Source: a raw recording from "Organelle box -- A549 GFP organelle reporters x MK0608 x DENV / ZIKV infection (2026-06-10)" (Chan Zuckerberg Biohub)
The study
Live A549 human lung adenocarcinoma cells carry a GFP organelle marker and an mCherry virus reporter. Wells are uninfected or infected with dengue or Zika virus, and receive MK-0608, which blocks viral genome replication, or its solvent DMSO. The collection allows organelles and reporters to be compared across these conditions.

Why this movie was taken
It is one of nine fields of well 010, uninfected with 30 µM MK-0608, a drug-only control. Fields of one well may overlap and are not independent replicates. Top left: GFP-SEC61B (endoplasmic reticulum), maximum projection, perhaps not the cells' whole depth. Top right: label-free phase, one plane. Bottom left: mCherry reporter pAL40, a dengue infection sensor; from general knowledge, such sensors sit in the ER and move into the nucleus when viral protease cuts them. Bottom right: merge, GFP green, mCherry magenta. Spinning-disk confocal, 0.352 µm per pixel. Only 4 frames, at 0, 6, 12 and 18 h after the first; cells can move, divide or detach unseen between them. Fluorescence is shown with fixed contrast and gamma 0.7; bright parts can saturate. Bleaching, drift and focus are uncorrected. Nobody chose the field for what it shows.

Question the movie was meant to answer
Without virus but with the drug, what do the cells, the ER marker and the sensor look like over 18 h, and does anything change?

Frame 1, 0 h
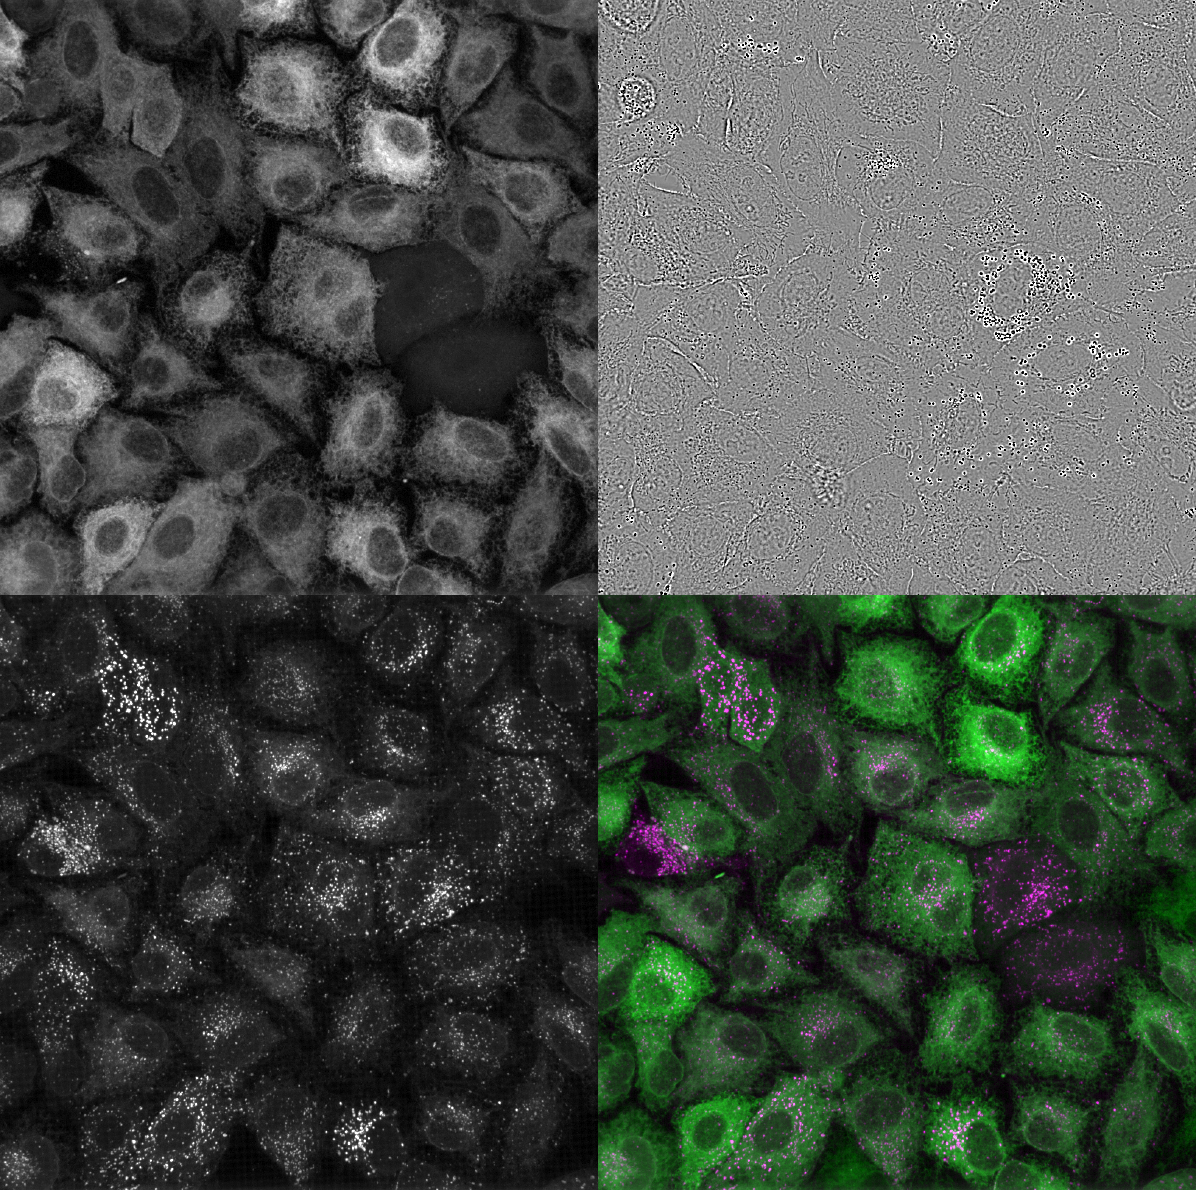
These A549 lung carcinoma cells provide the no-virus baseline for two reporters. SEC61B belongs to the ER protein-translocation channel, so its GFP tag traces the ER and the nuclear envelope continuous with it. The mCherry sensor should not accumulate in the nucleus unless dengue protease cuts it. MK-0608 is a nucleoside analogue that, as its triphosphate, inhibits viral RNA polymerases (PMC4862633); with no virus to act on, it leaves the question of whether the drug alone disturbs the cells, their ER or the sensor.

At the start, the cells form a nearly confluent, spread layer. Their ER looks ordinary: dense around the nucleus, outlining it as a rim, and opening into a lacy network at the edges. Expression is mosaic in both directions. Two broad neighbours and a third cell across the layer have almost no GFP yet carry sensor, while at the lower edge GFP-bearing cytoplasm has almost no sensor, so the two levels are not tightly coupled.

The sensor is not concentrated in nuclei, where its haze is no stronger than in the surrounding cytoplasm, consistent with no cleavage. Nor does it simply trace the ER: over that faint haze it forms puncta, often clustered beside the nucleus. These are probably lysosomes, where mCherry stays fluorescent (PMC3931630), though aggregates are possible. Phase shows refractile granules, perhaps lipid droplets, ringing the nuclei of the GFP-poor pair and lying in some other cells. Without a pre-drug frame, none of this can be attributed to MK-0608.

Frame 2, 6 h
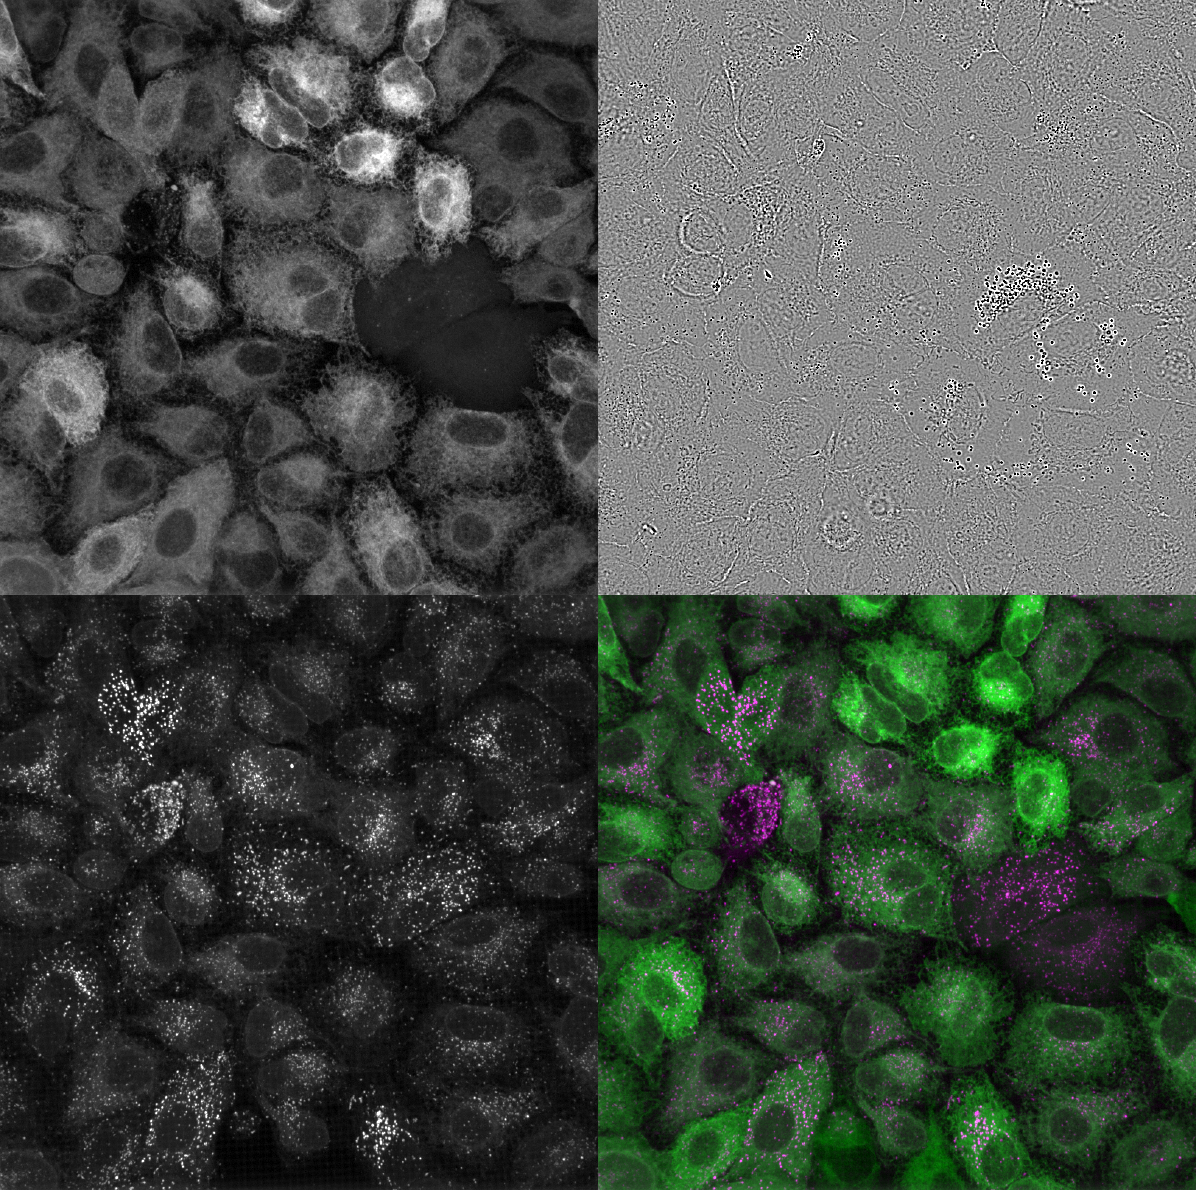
The cells keep moving, and probably dividing, while neither reporter shows a field-wide change in pattern. Among the strongest SEC61B expressers, closely apposed or smaller cells now stand where fewer, broader cells did; two lie side by side with long nuclei facing across their shared border. These are probably daughters sharing an inherited expression level, though no mitosis was caught and migration could contribute. Beside the third GFP-poor cell, two small rounded cells lie together; they may have just divided or be poorly attached. Proliferation would fit MK-0608 targeting the viral polymerase rather than host DNA synthesis, but one field cannot prove it.

The ER still forms a nuclear rim, dense perinuclear sheets and a peripheral network, with no general collapse or vacuolation. No nucleus has become enriched in sensor, as expected without dengue protease.

In the upper cell of the GFP-poor pair, two organelle populations part ways. Sensor puncta spread outward, as motile endolysosomes could do, while the refractile granules draw from a ring around the nucleus into a crescent on one side, their spread falling from about 13 to 10 µm. The granules are therefore probably not the sensor compartment. The lower cell's granules stay dispersed.

The third GFP-poor cell has moved about 35 µm inward and become more compact, perhaps by partly retracting.

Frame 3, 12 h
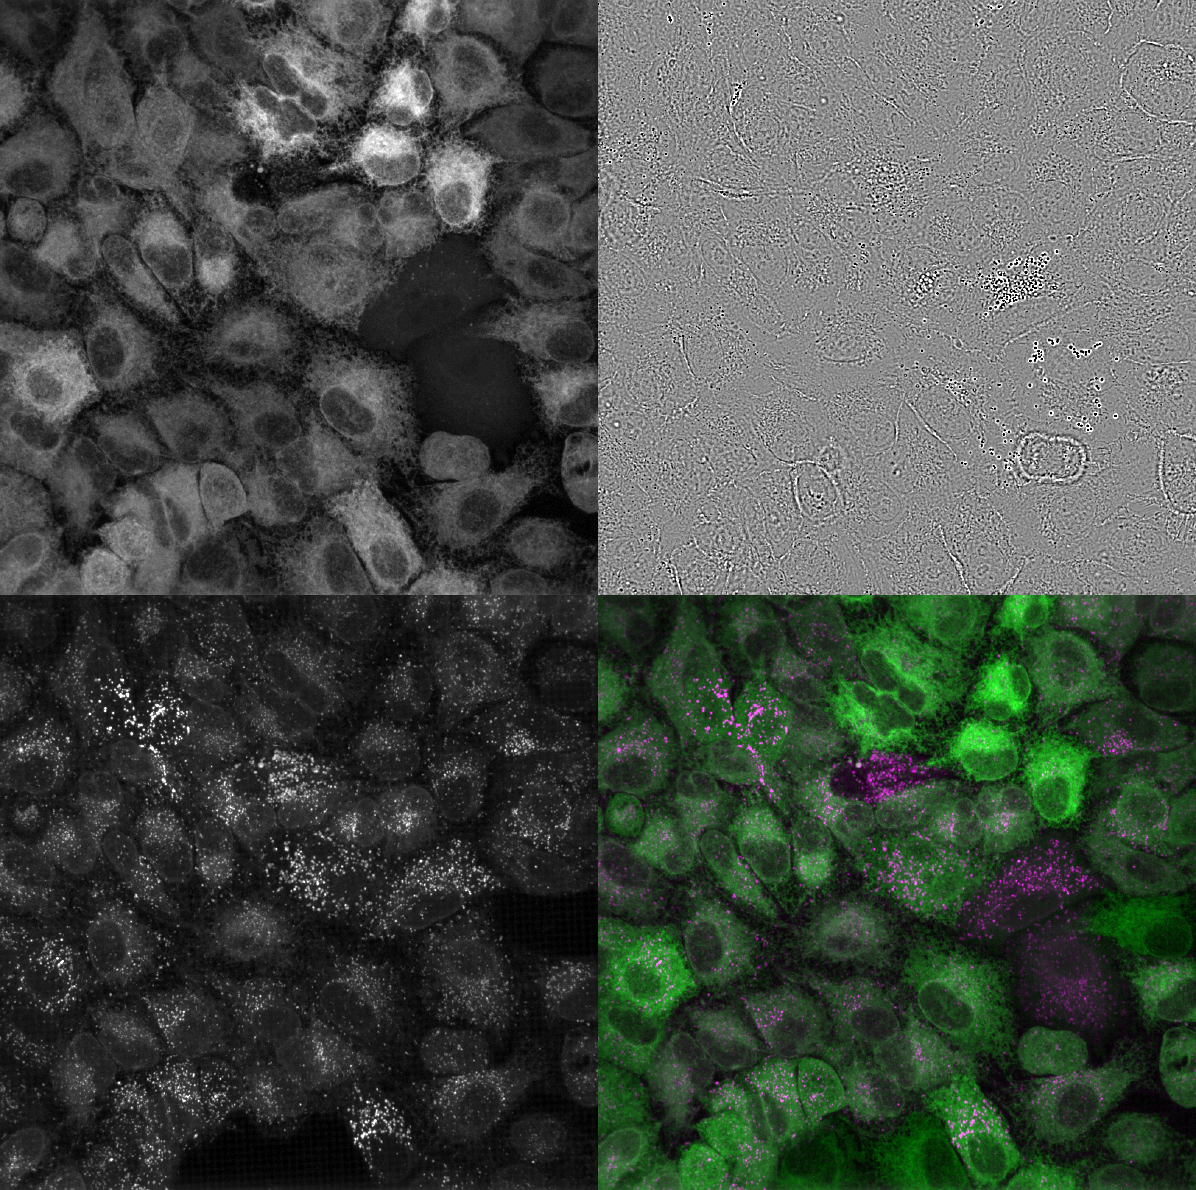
Division is now the layer's main activity, seen mostly through its products. Near the lower edge, one strongly SEC61B-expressing cell has given way to two small, compact cells of similar level, and beside them a broad cell with one nucleus is replaced by two flattened nuclei facing across a thin line. Both are probably daughter pairs. A rounded cell cut by the field's edge shows no nuclear rim, and its ER surrounds a dark central cleft. Mitotic cells keep SEC61B out of the spindle zone in this way (PMC9066052), so it is probably in mitosis despite MK-0608.

Beside the lower GFP-poor cell, a compact cell with a thick phase edge sits where a spread cell lay. Its outline is notched and ER fills it with no clear chromosome-free zone, so it may be in late cytokinesis, or rounded for another reason. A domed, compact cell lower in the layer likewise lacks such a zone, so its rounding alone does not show mitosis.

The third GFP-poor cell has moved about another 46 µm and stretched sideways, keeping its sensor puncta; migration now explains its earlier compaction better than injury. In the upper cell of the GFP-poor pair, refractile granules continue to gather, perhaps by transport, their spread falling from about 10 to 8 µm, though a single phase plane could miss some.

Elsewhere the ER keeps its rim and network. Sensor remains punctate without nuclear accumulation, so there is still no sign of cleavage.

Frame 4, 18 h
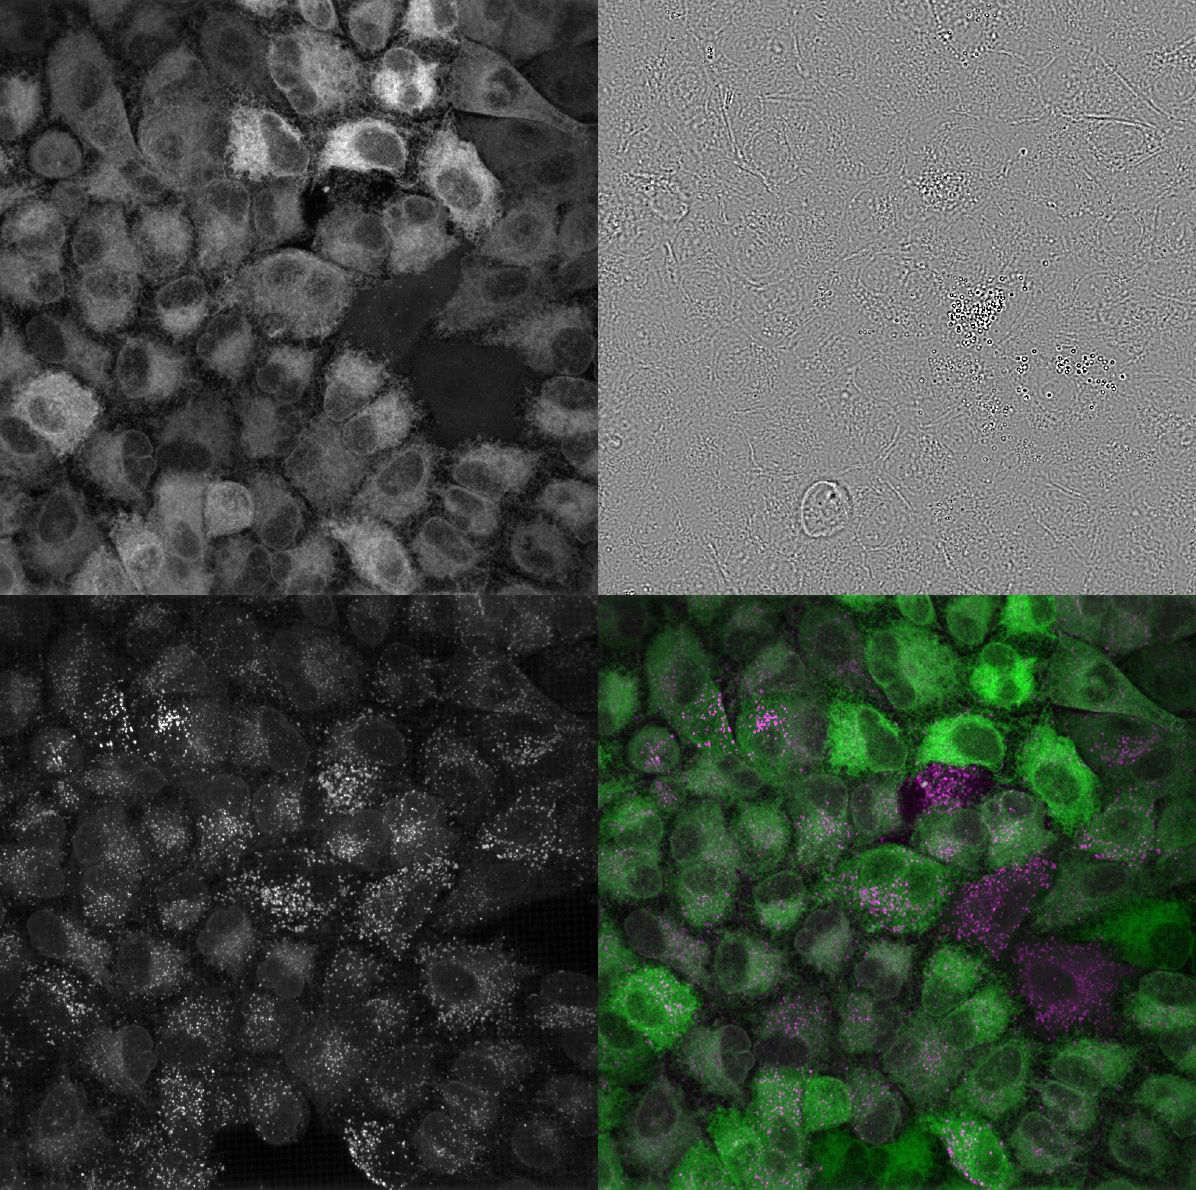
The dividing-cell reading from 12 h gains support: beside the lower GFP-poor cell, the pinched, compact cell is gone and small, flattened cells with clear nuclear rims are packed there, including a closely apposed pair, as expected if cytokinesis finished and the envelopes re-formed. Six hours apart, which cell came from which stays uncertain. Nearby, a broad cell has given way to two smaller ones of similar SEC61B level, their nuclei facing each other, probably also daughters. The field now holds roughly 75–80 nuclei, against about 55 at 0 h, so 30 µM MK-0608 apparently does not stop division.

Rounding alone is weaker evidence. A compact cell lower in the layer is still rounded, with ER filling it and no chromosome-free zone, so it is more probably poorly attached, overlapping or dying than held in mitosis.

The third GFP-poor cell has shortened again after advancing about 19 µm. The upper cell's refractile granules are tighter still, spread over about 7 µm; the lower cell's have shifted to one side without clearly tightening. The phase plane has slipped out of focus, so fewer granules elsewhere need not mean loss. Lobed nuclei are common in the crowded layer, as they also are in vehicle-treated fields.

ER architecture persists and no nucleus gains sensor. The brightest sensor puncta have faded gradually, by about 30% since 0 h, while mean sensor signal is nearly unchanged. Sharing among daughters, bleaching or focus could cause this, and vehicle-treated fields fade by about 20%, so it is not evidence of a drug effect.

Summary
Uninfected A549 cells carry SEC61B, which marks the ER and nuclear envelope, and a sensor expected to enter the nucleus only after dengue protease cuts it. At 0 h the nearly confluent layer has an ordinary ER: perinuclear sheets, a nuclear rim and a lacy periphery. The sensor lies mostly in cytoplasmic puncta. By 6 h smaller, closely apposed cells replace some broad ones, probably through division plus migration. At 12 h more daughter-like pairs have appeared, one cell is compact and pinched, and a rounded cell at the field's edge is probably in mitosis. By 18 h small flattened cells with nuclear rims occupy the pinched cell's place, and the layer has gone from about 55 to roughly 75–80 nuclei. A GFP-poor, sensor-rich cell migrates about 100 µm through the layer, changing shape as it goes. In the upper of the two other GFP-poor cells, refractile granules gather progressively from a perinuclear ring into a cluster; in the lower they shift with little tightening. One domed cell stays rounded from 12 to 18 h. Throughout, the ER keeps its architecture and the sensor stays punctate without nuclear enrichment, though its brightest puncta fade by about 30%.

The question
Largely answered for description, only partly for cause. In the drug alone, cells stay largely attached, mobile and dividing, the ER keeps its rim and network, and the sensor shows no protease-like activation. What changes is cell number, crowding, shape, granule position and puncta brightness. Two vehicle (DMSO) fields of the same experiment look alike: they crowd, contain mitotic and lobed-nucleus cells and GFP-poor cells, and keep the sensor out of nuclei, so nothing here is clearly drug-specific. Puncta fade slightly less there, about 20%, too small a difference over too few wells to assign to MK-0608. The sensor's silence is meaningful, because in a dengue-infected DMSO field it fills most nuclei by 18 h. There is no pre-drug frame, six-hour gaps hide deaths and identity swaps, and one well per condition cannot exclude a modest effect on growth.

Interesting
First, sensor puncta do not simply follow SEC61B, although a related uncut reporter co-localizes with the ER (PMC9640912). They may be lysosomes, where mCherry persists (PMC3931630), or aggregates, leaving less intact sensor in the ER. The mismatch is clear and also present with DMSO; the identity is a guess. LAMP1 or LysoTracker co-imaging, and blots for full-length and cleaved sensor, would test it.

Second, expression is mosaic in both directions from the first frame: some cells have sensor but little GFP, while others, at the lower edge, have GFP but almost no sensor. This probably reflects integration or silencing, and sensor-poor cells could be miscounted as uninfected. I am confident of the mosaicism. Sorting and infecting the subpopulations, with viral antigen staining, would measure the miscount.

Third, refractile granules in the upper GFP-poor cell contract from a spread of about 13 to 7 µm, while at 6 h its sensor puncta disperse, so the two are probably different organelles. The granules may be lipid droplets under transport; the clustering is clear in one cell, but apparent loss elsewhere coincides with defocus at 18 h. BODIPY z-stacks, with DMSO controls and microtubule inhibitors, would test this.

